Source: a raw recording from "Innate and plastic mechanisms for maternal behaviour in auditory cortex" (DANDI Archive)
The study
The authors image calcium in excitatory or inhibitory neurons of the auditory cortex of female mice while playing tones, recorded pup distress calls, or calls morphed in tempo. They ask how much of the cortex's sensitivity to pup calls is innate and how experience with pups and oxytocin shape it.

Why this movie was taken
It is one of many recordings made to compare cortical activity before and after co-housing with a mother and litter. This is the baseline of a pup-naive virgin female; prototypical pup calls (most common interval between syllables) were played, and the session name suggests calls 71b, j6a and 61f. Sound times are not stored. One grey panel shows in vivo two-photon imaging of a calcium indicator in excitatory neurons (indicator not named); a cell brightens as calcium rises with firing. About 0.26 s per frame, 59 s, cut from a longer recording (raw frames 156-389 of 1220). Each frame is a running mean of 3 (0.8 s), lightly smoothed, with fixed contrast, gamma 0.7 and no motion or bleaching correction. The scale is not recorded; orientation may be rotated or mirrored. The excerpt was not chosen for content and may be uneventful.

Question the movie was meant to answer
Which cells, if any, change brightness during this period, when and for how long, and do they change singly or together?

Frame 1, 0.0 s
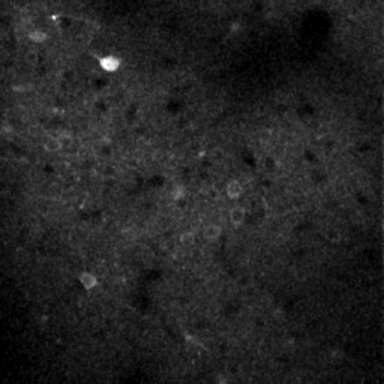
The excitatory neurons of this virgin female's auditory cortex carry a calcium indicator. When one fires, calcium enters through voltage-gated channels, the indicator brightens, and pumps and buffers then clear the calcium over about a second or so, so single spikes blur into slower transients. Thalamic and local cortical inputs drive these cells, and inhibitory neurons, not reported here, normally keep cortical firing sparse. The experiment asks which cells respond to prototypical pup calls before she has any experience of pups, though the sound times are unknown here.

At this moment the population looks mostly quiet. A small cluster of somata near the middle of the field shows as dim rings, the indicator filling the cytoplasm around a darker nucleus, as expected in healthy resting cells. They sit in faintly glowing neuropil of dendrites and axons. Dark gaps are probably unlabelled cells and vessels, and the broad dim region probably lies beneath a surface vessel.

One soma, with a process leaving it, far outshines the rest, and a second compact soma is moderately bright. Either could be firing, but high indicator expression or chronically raised calcium would look the same. The bright cell's nearly filled nucleus makes overexpression plausible; only change over time can decide.

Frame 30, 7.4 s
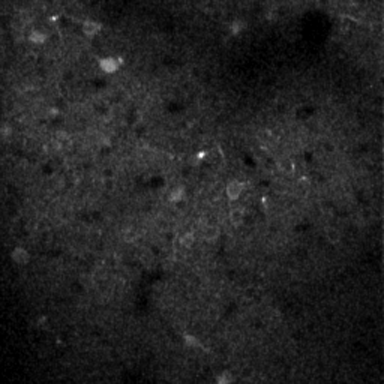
The excitatory neurons are firing sparsely and mostly one at a time, not as a population. The moderately bright soma fires first: its signal climbs clearly to 0.8 s, halves in about another 0.8 s and fades almost into the neuropil by 4.9 s, as expected when firing stops and pumps clear the calcium. That rules out high expression as the main cause of its brightness. The brightest soma dims until about 1.3 s, fires again by 2.3 s and once more at 4.9 s, then falls slowly. It probably fires in bouts, perhaps over a high baseline.

A soma cut by the field's margin switches on between 1 and 2 s and stays lit until about 6 s, long enough to suggest repeated firing. A ring-shaped soma near the brightest cell peaks around 4.9 s as the brightest cell fires again, and another ring far to the side appears and stays lit. The central ring cells change little and the dark gaps stay in place, so tissue movement does not explain these rises.

Isolated points flash elsewhere, and by 6.1–7.4 s several points and short segments light up beside the central cluster. These are probably active dendrites or axons, perhaps branches of one neuron. Without sound times, evoked and spontaneous firing cannot be separated.

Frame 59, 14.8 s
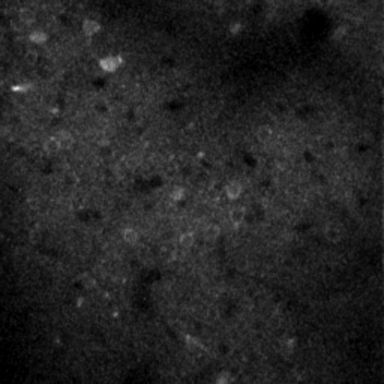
The excitatory neurons still fire sparsely, and the brightest soma now shows a discrete bout. It sank to its lower level by 9.5 s, peaked at about 10.2 s with its process lit, then declined gradually, pausing near 12 s and still above its resting level at 14.8 s. That outlasts a transient from one spike, so it probably fired repeatedly or clears calcium slowly. As the bout began its rim briefly outshone the nucleus, which caught up within about a second. At rest the nucleus is about as bright as the rim, so the indicator seems to enter it. In other cortical neurons, indicator filling the nucleus accompanies heavy or long expression (PMC5904127), so overexpression stays plausible.

A ring-shaped soma some distance away brightened at 10.0 s too, but faded by 11.3 s; one coincidence could be shared input or chance. The points and segments beside the central cluster faded together by 10.0 s, consistent with branches of one neuron. A short process near the field's edge lit at 8.7 s, sank, and rose again by 14.8 s.

As the bright cell fell, its ring-shaped neighbour rose at 13.1 s and a small spot against it peaked at 13.8 s. These two had also risen together at 4.9 s, so the spot may belong to the neighbour's dendrites rather than to the bright cell. No population-wide response appeared.

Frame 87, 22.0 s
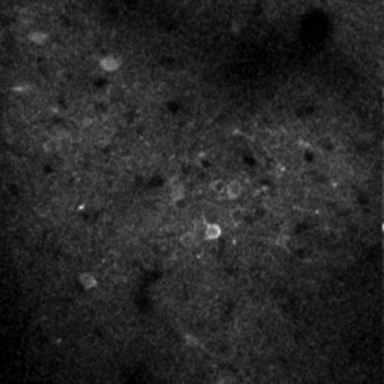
The excitatory neurons still take turns, but the last moment brings the first sign of local co-activity. The brightest soma fired a second discrete bout: it stayed low through 17.7 s, was very bright at 18.4 s with its process lit, and sank to its earlier level by 22.0 s. This fast rise and slower fall fit a burst of spikes followed by calcium clearance. Its rim again led the nucleus.

As it faded, a central soma lit with a thin process, peaking at about 19.7 s and fading by 21 s. The soma that was moderately bright at the start climbed more gradually, peaking around 20.7 s, so these cells were not locked together.

By 22.0 s a previously dim ring cell in the central cluster had switched on, with a process leaving it. Thin segments and points lit around it, and a small ring soma began to appear nearby. These could be the cell's own dendrites, or neighbours and axons sharing an input; a call is possible but untestable here. The dark unlabelled gaps and vessel shadows kept their places, so a shift of the imaging plane is unlikely to have produced this onset.

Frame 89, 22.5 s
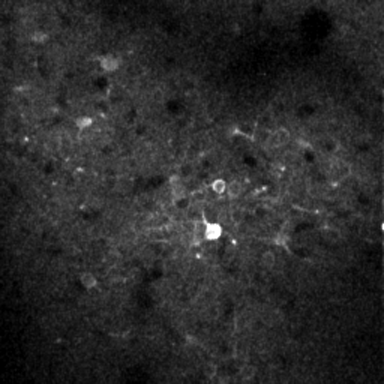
The excitatory neurons now fire as a local population for the first time, and their neuropil surges with them. The central ring cell that switched on at 22.0 s nears saturation by 22.5 s. Its process and two small spots beside it brighten in step, so the spots are probably its own dendrites crossing the plane. A small ring cell in the same cluster follows about a quarter of a second later, and other somata with processes emerge together, some far from the cluster. Between them the neuropil brightens by about half in the centre of the field, but not measurably beneath the dim vessel region.

Neuropil sums the calcium of many axons and dendrites, so the local circuit was probably driven together, including cells outside the plane. A depth shift is a poor explanation: vessel shadows and dark gaps stay in place, and other resting somata keep their brightness. Shared thalamic or cortical input, perhaps a call, could recruit these cells; in other mice, awake auditory cortex also produces brief population events without sound (PMC9534770). Recruitment is selective. The brightest soma of the earlier notes stays at its low level, and the small ring cell's immediate neighbour does not rise.

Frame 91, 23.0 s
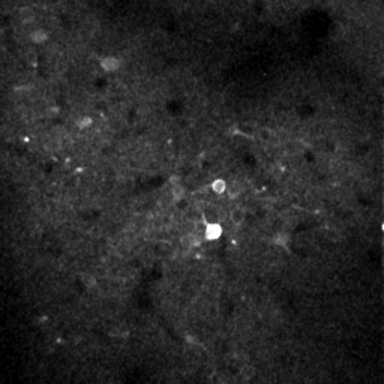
The population event is already passing: most of the recruited cells and the neuropil are clearing calcium, while the central ring cell and the small ring cell hold theirs. The central ring cell remains near saturation, so calcium is still entering or has not yet been cleared; the clipped signal cannot separate continued spiking from slow decay. The small ring cell peaks near 22.8 s and keeps a bright rim as its interior fills, probably because nuclear calcium follows the cytoplasm.

The two spots beside the central ring cell dim, the lower one more, and fine processes, faint rings and several distant somata fade within half a second of their shared 22.5 s peak. Thin dendrites can clear calcium faster than a soma, having more membrane per volume, and cells that fired fewer spikes would return sooner. Because the dark landmarks have not moved and the same structures rose and fell together, the decline looks like calcium clearance across one co-active group. The two ring cells probably fired longest or hardest. The brightest soma of the earlier notes still takes no part.

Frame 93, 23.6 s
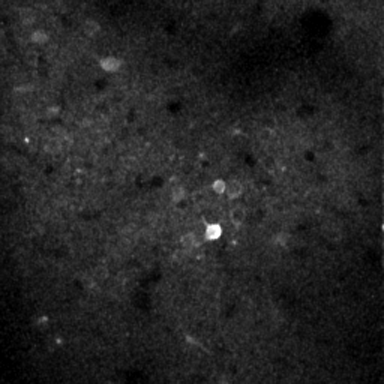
The burst is ending, and the two ring cells are now clearing calcium together. The small ring cell drops steadily through 23.3 s and is much dimmer by 23.6 s, with its beaded process nearly gone, so its firing has probably slowed or stopped. Its rim falls more than its nucleus, leaving it almost evenly filled, as expected if cytoplasmic calcium is pumped out first while nuclear calcium lags. The central ring cell falls less, its process and the two nearby spots dimming with it. Clipping hid its peak, so it may have started higher or fired longer.

The neuropil has returned most of the way to its earlier level, and as it fades the nearby resting ring cells become easier to see. One distant soma that joined the event is largely gone by 23.3–23.6 s. The brightest soma of the earlier notes stays at the low level it held throughout, so it belongs to a different active group. The whole event, from onset to near-recovery of the neuropil, takes roughly two seconds.

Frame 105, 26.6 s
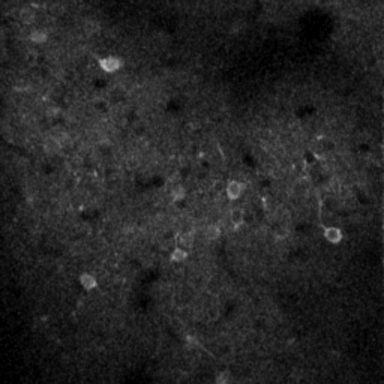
The excitatory neurons hand activity on to a different set of cells. The central ring cell clears its calcium over about three seconds and is almost back in the neuropil by 26.6 s, while the small ring cell recovers sooner, by about 26 s. The central ring cell's slower return fits a longer or stronger burst.

The soma that was moderately bright at the start was barely visible at 24.1 s, bright with processes by 24.6 s, peaked at 25.1 s and then faded gradually: a fast rise and slow decay, as after a spike burst. A small soma in the central cluster rose weakly with it at 24.6 s.

By 26.6 s a far soma lights abruptly with a long process, probably a dendrite filling with calcium. The same small soma rises again, more strongly, a central ring cell that had ignored the 22.5 s event brightens modestly, and the brightest soma of the earlier notes recovers part of its signal. Shared input, perhaps a call, could recruit them. Almost none of these cells led the 22.5 s event, so co-active groups change membership from one moment to the next.

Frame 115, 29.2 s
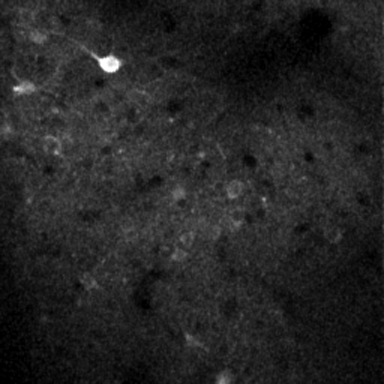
The excitatory neurons again pass activity from one small set to another. The far soma with the long process peaks near 27.1 s and halves in about 0.8 s, as expected after a brief spike burst. The small soma in the central cluster peaks at the same time with its process lit and decays alongside it, so these two cells may have shared an input, though chance remains possible.

As they fade, a short bright structure near the field's edge, probably a thick neurite, brightens from about 27 s and peaks at 28.4 s. It had lit several times before. The brightest soma of the earlier notes, already partly lit at 26.6 s, dims until 27.4 s, recovers partly, then jumps to near saturation by 29.2 s with its process filling, a fresh and strong burst. Its rim again leads its nucleus.

The edge structure seems to broaden at 29.2 s because a separate soma beside it switches on with a curved process, while the short bright part itself is fading. Another soma at the edge rises at the same time, so the strong burst comes with a few neighbours firing on its side of the field. The resting central ring cells do not join, so this is not a population-wide response.

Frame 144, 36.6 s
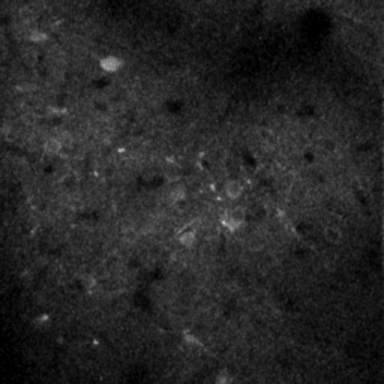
The strongly driven soma, the brightest since the start, clears its calcium slowly while a small central group switches on twice. The soma stays saturated at 30.5 s, then fades steadily but is still above its resting level at 36.6 s. Its process is nearly gone by 32.8 s, as expected if thin dendrites clear faster than a soma. The dimmer nucleus seen at 29.2 s has filled in, probably because nuclear calcium lags. A six-second decline outlasts ordinary clearance after one burst, so the cell probably kept spiking at a falling rate, or heavy indicator loading slowed its calcium removal.

A central soma and nearby points brighten together around 30.5 s, fade by 32.8 s and return strongly at 36.6 s, with fine segments beside them. The same soma had lit with its process at 19.7 s, so this is a neuron firing repeatedly with its own branches or with cells sharing its input; the dark landmarks stay put each time. Elsewhere the initially moderately bright soma and the ring-shaped neighbour of the strongly driven cell each brighten briefly, at about 31 and 32 s. One point flashes at 31.7 and 35.3 s without its neighbours, probably a dendrite or axon, and the soma at the field's margin brightens briefly at 35.3 s. Most cells stay quiet.

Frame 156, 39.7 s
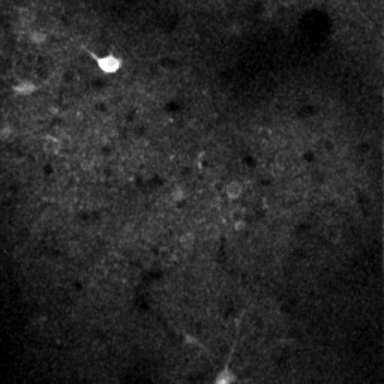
The strongly driven soma fires another strong burst, this time with several partners. Its calcium keeps falling until about 38.9 s, rises at 39.2 s with the rim ahead of the nucleus, and nears saturation by 39.7 s as its process fills. Calcium entering through the membrane would light the rim first. Firing again before full recovery shows the cell is still excitable, but does not settle whether its slow decline came from continued spiking or slow clearance.

The soma at the field's margin, which had fired briefly at 35.3 s, brightens over the same half second, filling a long, thin process, probably a dendrite. The soma beside the short edge neurite and another soma at that edge rise in step too, as they did with the burst at 29.2 s. This second coincidence makes shared input, perhaps a call, more likely than chance.

Before this, the central group fades by 37.6 s, while the short neurite near the edge lights from 37.6 s, peaks around 38.1 s and declines. By 39.7 s the soma next to it has taken over, which is why the outline looks broader. The central ring cells stay mostly quiet.

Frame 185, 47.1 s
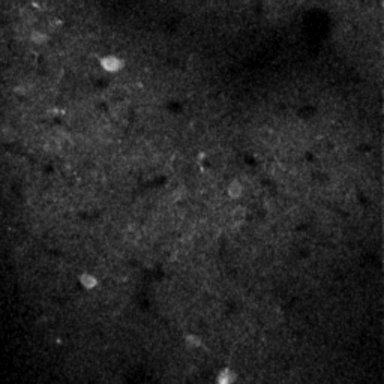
The excitatory neurons keep firing in small, staggered groups while the strongly driven soma clears its calcium slowly once more. That soma stays saturated until about 43 s, its process fading first, then dims but is still bright at 47.1 s. The repeat suggests a lasting trait of this cell, either prolonged firing or slow clearance from heavy indicator loading; clipping prevents a choice.

The soma that was moderately bright at the start, invisible at 39.7 s, returns as a ring by 41.0 s and is bright with its processes from 42.2 s. It dips only partly near 45 s, brightens again at 45.8 s and then fades, rim before nucleus. It probably fired a run of bursts over about five seconds, with nuclear calcium lagging.

Others take different turns: the short neurite near the edge re-brightens at 43 s, and the ring soma that had lit at 10.0 s lights briefly again at 44.5 s. The soma at the field's margin stays lit, so its match with the strongly driven cell did not become a shared time course. Staggered peaks argue against one common call response, though sound times are unknown.

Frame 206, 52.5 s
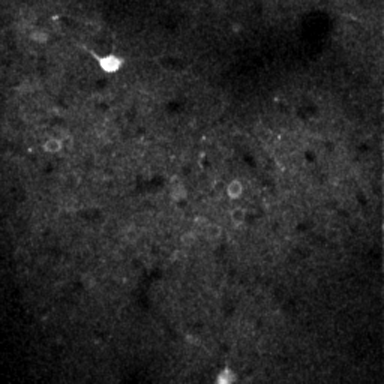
The strongly driven soma keeps re-firing before its calcium clears, and its last burst coincides with a change in the active set. It brightens again by 48.9 s, with the small spot against it lit, dims by 51.7 s, then rises from 52.0 s to near saturation by 52.5 s as its process fills. These rises interrupting the decay support repeated spiking as part of its slow decline, though slow clearance may still add to it.

Its ring-shaped neighbour, last active at about 32 s, appears at 48.1 s, peaks around 48.9 s and is gone by 51.7 s, as after a brief burst. The spot rises with this neighbour again, as at 4.9 and 13 s, which fits a dendrite of that cell. The soma with the long run of bursts fades by 48.9 s, recovers partly at 49.7 s and then goes dark. In the centre, one ring cell lights at 50.7 s and falls as its neighbour rises from 51.7 s, so even adjacent cells fire at different times.

At 52.5 s the distant ring soma that had fired at 10.0 and 44.5 s appears again. It has repeated such brief transients while the tissue stayed in place, so firing explains it better than exposure by a depth shift. The margin soma stays lit throughout.

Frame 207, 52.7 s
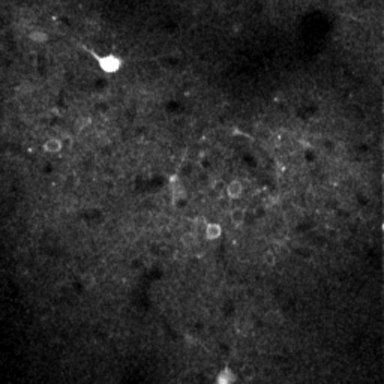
The central ring cell that saturated at 22.5 s switches on again within a single frame step, and other members of that earlier group light with it. It was only a faint outline at 52.5 s. Now its rim is bright, its nucleus lags and a short process leaves it, as expected when a spike burst drives calcium in through the membrane. Because each frame averages about 0.8 s, the true rise is probably steeper.

Around it, a bright point with a thin process and a short branched segment light up in step. Both had risen weakly in the earlier event, so they are probably dendrites or cell parts of neurons belonging to the same group. Shared local or thalamic input, perhaps a call, could recruit them together. The dark gaps and vessel shadows stay where they were, so the fine structures appear because calcium rises in them. The ring cell that lit at 52.2 s dims slightly only because its own earlier transient is decaying.

The strongly driven soma, which stayed low in the first event, stays saturated now after a rise that began slightly earlier, its process filling further; the margin soma and the distant ring soma stay lit, so recruitment is selective.

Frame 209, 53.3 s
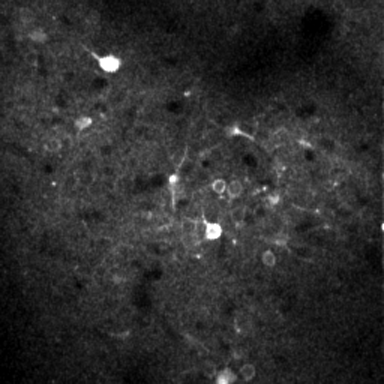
The recruited ring cell keeps firing, and the population event of 22.5 s repeats almost member for member. Its rim nears saturation by 53.3 s as its nucleus fills behind it and its process lights, so calcium is still entering faster than the cell can clear it. The bright point with its process, the branched segment, a soma some distance away and several other somata climb in step. The small ring cell again follows the central one, this time by about 0.4 s, while its immediate neighbour does not join. The neuropil in the centre brightens by about two-thirds.

The two onsets are 30.7 s apart. In another recording of this mouse, with tempo-morphed calls, the same ring cell and one of its partners rise about every 10.2 s, as if driven by regularly spaced calls. Three such intervals make 30.7 s, so a call that comes round on every third presentation is a good guess. A spontaneously recurring assembly remains possible, because the sound times are not stored.

The dark landmarks have not moved, so a depth shift is a poor explanation. The distant ring soma fades within half a second, as it did after its earlier brief transients. The strongly driven soma stays saturated, its process dimming slightly.

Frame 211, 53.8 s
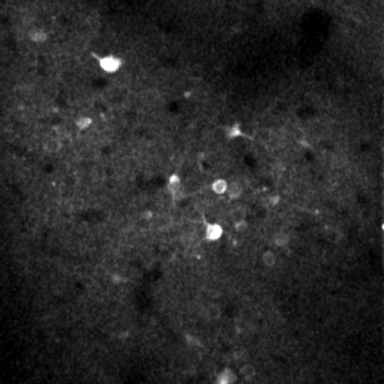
The population event is passing its peak: the recruited ring cell holds high calcium and the small ring cell reaches its own peak, while most other members begin to clear. The recruited cell's nucleus fills until most of the soma is near saturation by 53.8 s, consistent with nuclear calcium catching up with the cytoplasm. The small ring cell's rim brightens at each step and its nucleus begins to fill. Its late but strong rise repeats its behaviour in the first event, which makes real firing the likely cause.

The neuropil and fine segments fade across the cluster, as thin processes would if they clear calcium faster than somata, and resting outlines show through as the glow falls. The bright point stays at its place while its processes dim. The dim disc beneath it is a resting soma visible since the start, so the cap is probably part of another neuron lying against it. The branched segment shortens as the cell body beside it fills. The dark landmarks remain fixed, so these changes can be read mainly as calcium falling at different rates.

The strongly driven soma stays saturated as its process shortens. The margin soma dims, so not every active cell follows the recruited group.

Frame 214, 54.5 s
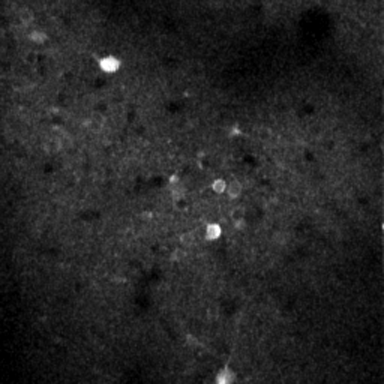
The co-active group is breaking up: the recruited ring cell and the small ring cell both lose signal, probably because calcium entry has slowed and clearance now dominates. The small ring cell passes its peak by 54.0 s and dims steadily to 54.5 s, its rim and interior now almost equal, as in the first event, which fits nuclear calcium lagging. The recruited cell declines less and stays bright, partly because clipping hides its peak, but its process is nearly gone by 54.3 s.

The capped soma, the soma with the shortened process and one away from the cluster fade together, as members of one recruited group would when their drive ends. The neuropil is already near its earlier level, so resting cells beside the small ring cell look sharper. The tissue has not yet moved, so clearance is enough to explain this decline.

The margin soma dims to about 54.0 s, then rebounds by 54.5 s with a thin process lit, probably firing again on its own schedule. The strongly driven soma remains near saturation as its process fades, so there is no uniform shutdown.

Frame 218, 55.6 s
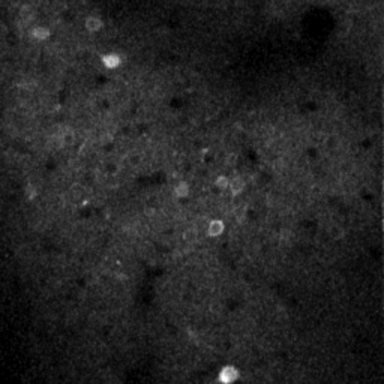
The active cells are losing signal together as calcium clears, but brain movement now begins and accounts for some of what changes. From about 54.8 s somata and unlabelled gaps shift the same way, by about one per cent of the field's width at 55.8 s, the first clear displacement of the excerpt. The cap vanishes from its soma, leaving an even disc, and the soma with the shortened process fades by 55.3 s. The ring-shaped neighbour of the strongly driven cell reappears from 55.0 s; it could be firing weakly or newly exposed.

The recruited ring cell drops steeply from 54.8 to 55.3 s, ending as a moderately bright rim around a dark nucleus. Its firing has probably slowed, but that dark nucleus also fits a new depth, so the fall cannot time its clearance. The small ring cell turns into a dim, filled disc.

The strongly driven soma, already fading slowly, dims quickly after 54.8 s, its process gone. The margin soma looks larger and rounder mainly because the tissue has moved inward and brought into view a cell that the field's edge had cut; its brightness may also have risen. Two isolated points light at 55.6 s, perhaps neurites. No new burst is convincing.

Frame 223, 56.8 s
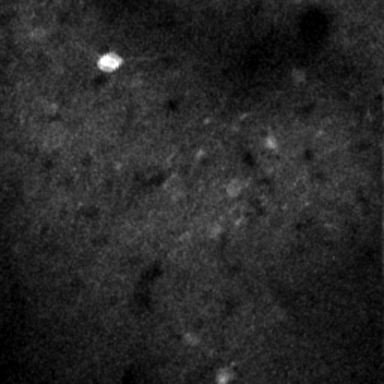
The excitatory neurons show one probable new burst while the rest of the field mostly loses signal. The strongly driven soma bottoms out at about 55.8 s, rises slightly at 56.3 s, then approaches saturation by 56.8 s, when thin processes show on both sides, consistent with renewed firing. The rim-first order of its earlier bursts is not clear this time. The cell also looks larger, so a plane nearer its middle could raise its signal and expose its processes without any spikes.

Continuing tissue movement makes that a real concern. The recruited ring cell turns into a dim, even disc by 56.3 s and nearly vanishes by 56.8 s, and resting cells that had held their brightness until now blur and fade, as if the plane is leaving them. The margin soma fades from 56.1 s, by clearance, movement or both. A small soma or neurite that lights at 56.6 s beyond the central cluster may be either firing or newly exposed. This is not convincing shared recruitment.

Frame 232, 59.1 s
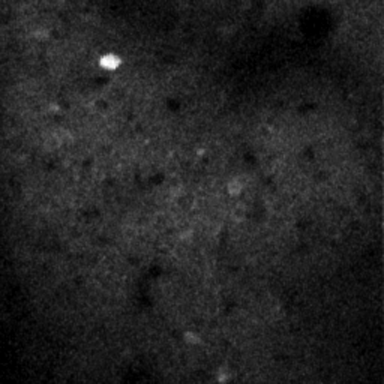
The strongly driven soma completes the probable burst from the last note, while no other excitatory neuron convincingly joins it. It reaches saturation by 57.3 s and begins to fade by about 58 s. This rise is as fast and strong as in its earlier bursts, which favours renewed firing, but the tissue stays displaced and the cell looks larger, so a depth change could have contributed. Its remaining process stays lit to 57.6 s and is gone by 58.9 s while the soma remains bright, as in its earlier bursts.

Points and short segments between the central cluster and the margin soma light together at 57.3 s and fade by 58.4 s. Faint resting rings blur and fade over the same period, and the field shifts sideways again near 58.4 s, so these are probably neurites crossing a shifting plane. The small soma or neurite that lit at 56.6 s is largely gone by 57.6 s, and the margin soma dims further.

The excerpt ends as it began, with sparse, staggered activity; without sound times, none of it can be assigned to pup calls with certainty.

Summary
Excitatory neurons of auditory cortex fire when thalamic and local input overcomes inhibition. Spikes admit calcium, brightening the indicator until pumps clear it. Here firing was mostly sparse and staggered, broken by two brief population events.

One soma, the brightest at 0.0 s and the "strongly driven" cell of later notes, fires in repeated bouts: near 2–5, 10, 18, 29–31, 40–43, 48–49 and 52–54 s, and probably at 57 s, when movement complicates the reading. It clears calcium over several seconds. It stays low during the first population event, where a different cell, the central ring cell, saturates.

That ring cell switches on at 22.0 and 52.7 s, each time with much the same set of somata, processes and surrounding neuropil. Vessel shadows and unlabelled gaps hold still during both events, so calcium explains them better than a depth shift. Clear tissue displacement begins only after 54.5 s and makes later changes hard to interpret.

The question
Largely answered, except for the link to sound. Most changes are single or in small groups. The strongly driven soma's bouts last about two to six seconds or more. The initially moderately bright soma fires at about 1, 21, 25, 31 and 42–46 s, and the ring soma near the strongly driven cell at 5, 13, 32 and 49 s. The margin soma is lit at 2–6 s, briefly at 28 and 35 s, and from 39.7 s until about 56 s. The strongly driven soma brightens with two somata at the field's edge at 29 and 40 s.

Two changes are collective. At 22.0–22.5 and 52.7–53.3 s the central ring cell, a small ring cell about a quarter to half a second later, and at least six other cells or cell parts brighten together, while central neuropil rises by 53% and 65%. Most members are fading within a second; the ring cells take two to four seconds. Clipping, averaging and late movement limit durations. Call responses are suggested, not proved.

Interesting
1. The same ensemble recurs 30.7 s apart, with the small ring cell following both times. In another recording of this mouse, with tempo-morphed calls, the central ring cell and one partner rise about every 10.2 s, one third of that interval. If calls came every 10.2 s and three calls took turns, as the session name hints, this naive female's cortex would hold an ensemble selective for one of them. A spontaneous assembly could also recur; awake auditory cortex has both evoked and ongoing population events (PMC9534770). I am confident of the recurrence, moderately of the link to sound, and less of the selectivity. Test: align the full recording to the sound log and ask whether the ensemble returns only with that call.

2. The strongly driven soma stays bright for seconds and often re-fires before recovering. It may spike persistently, or clear calcium slowly through heavy indicator loading; its filled nucleus would fit overexpression (PMC5904127). Slow decline: fairly sure; cause: unknown. Test: targeted recording during imaging, with unclipped intensities.

3. Rims lead nuclei as bursts begin, as in the strongly driven soma at 10, 18, 29 and 39 s, and nuclei lag as the small ring cell clears. In hippocampal neurons somatic calcium crosses the nuclear envelope freely, and nuclear calcium drives activity-dependent genes (PMC1950097), so the lag may simply reflect diffusion into the nucleus. Fairly sure of the order, since it occurs without tissue movement; the gene link here is speculation. Test: fast imaging with nucleus-targeted and cytoplasmic indicators.

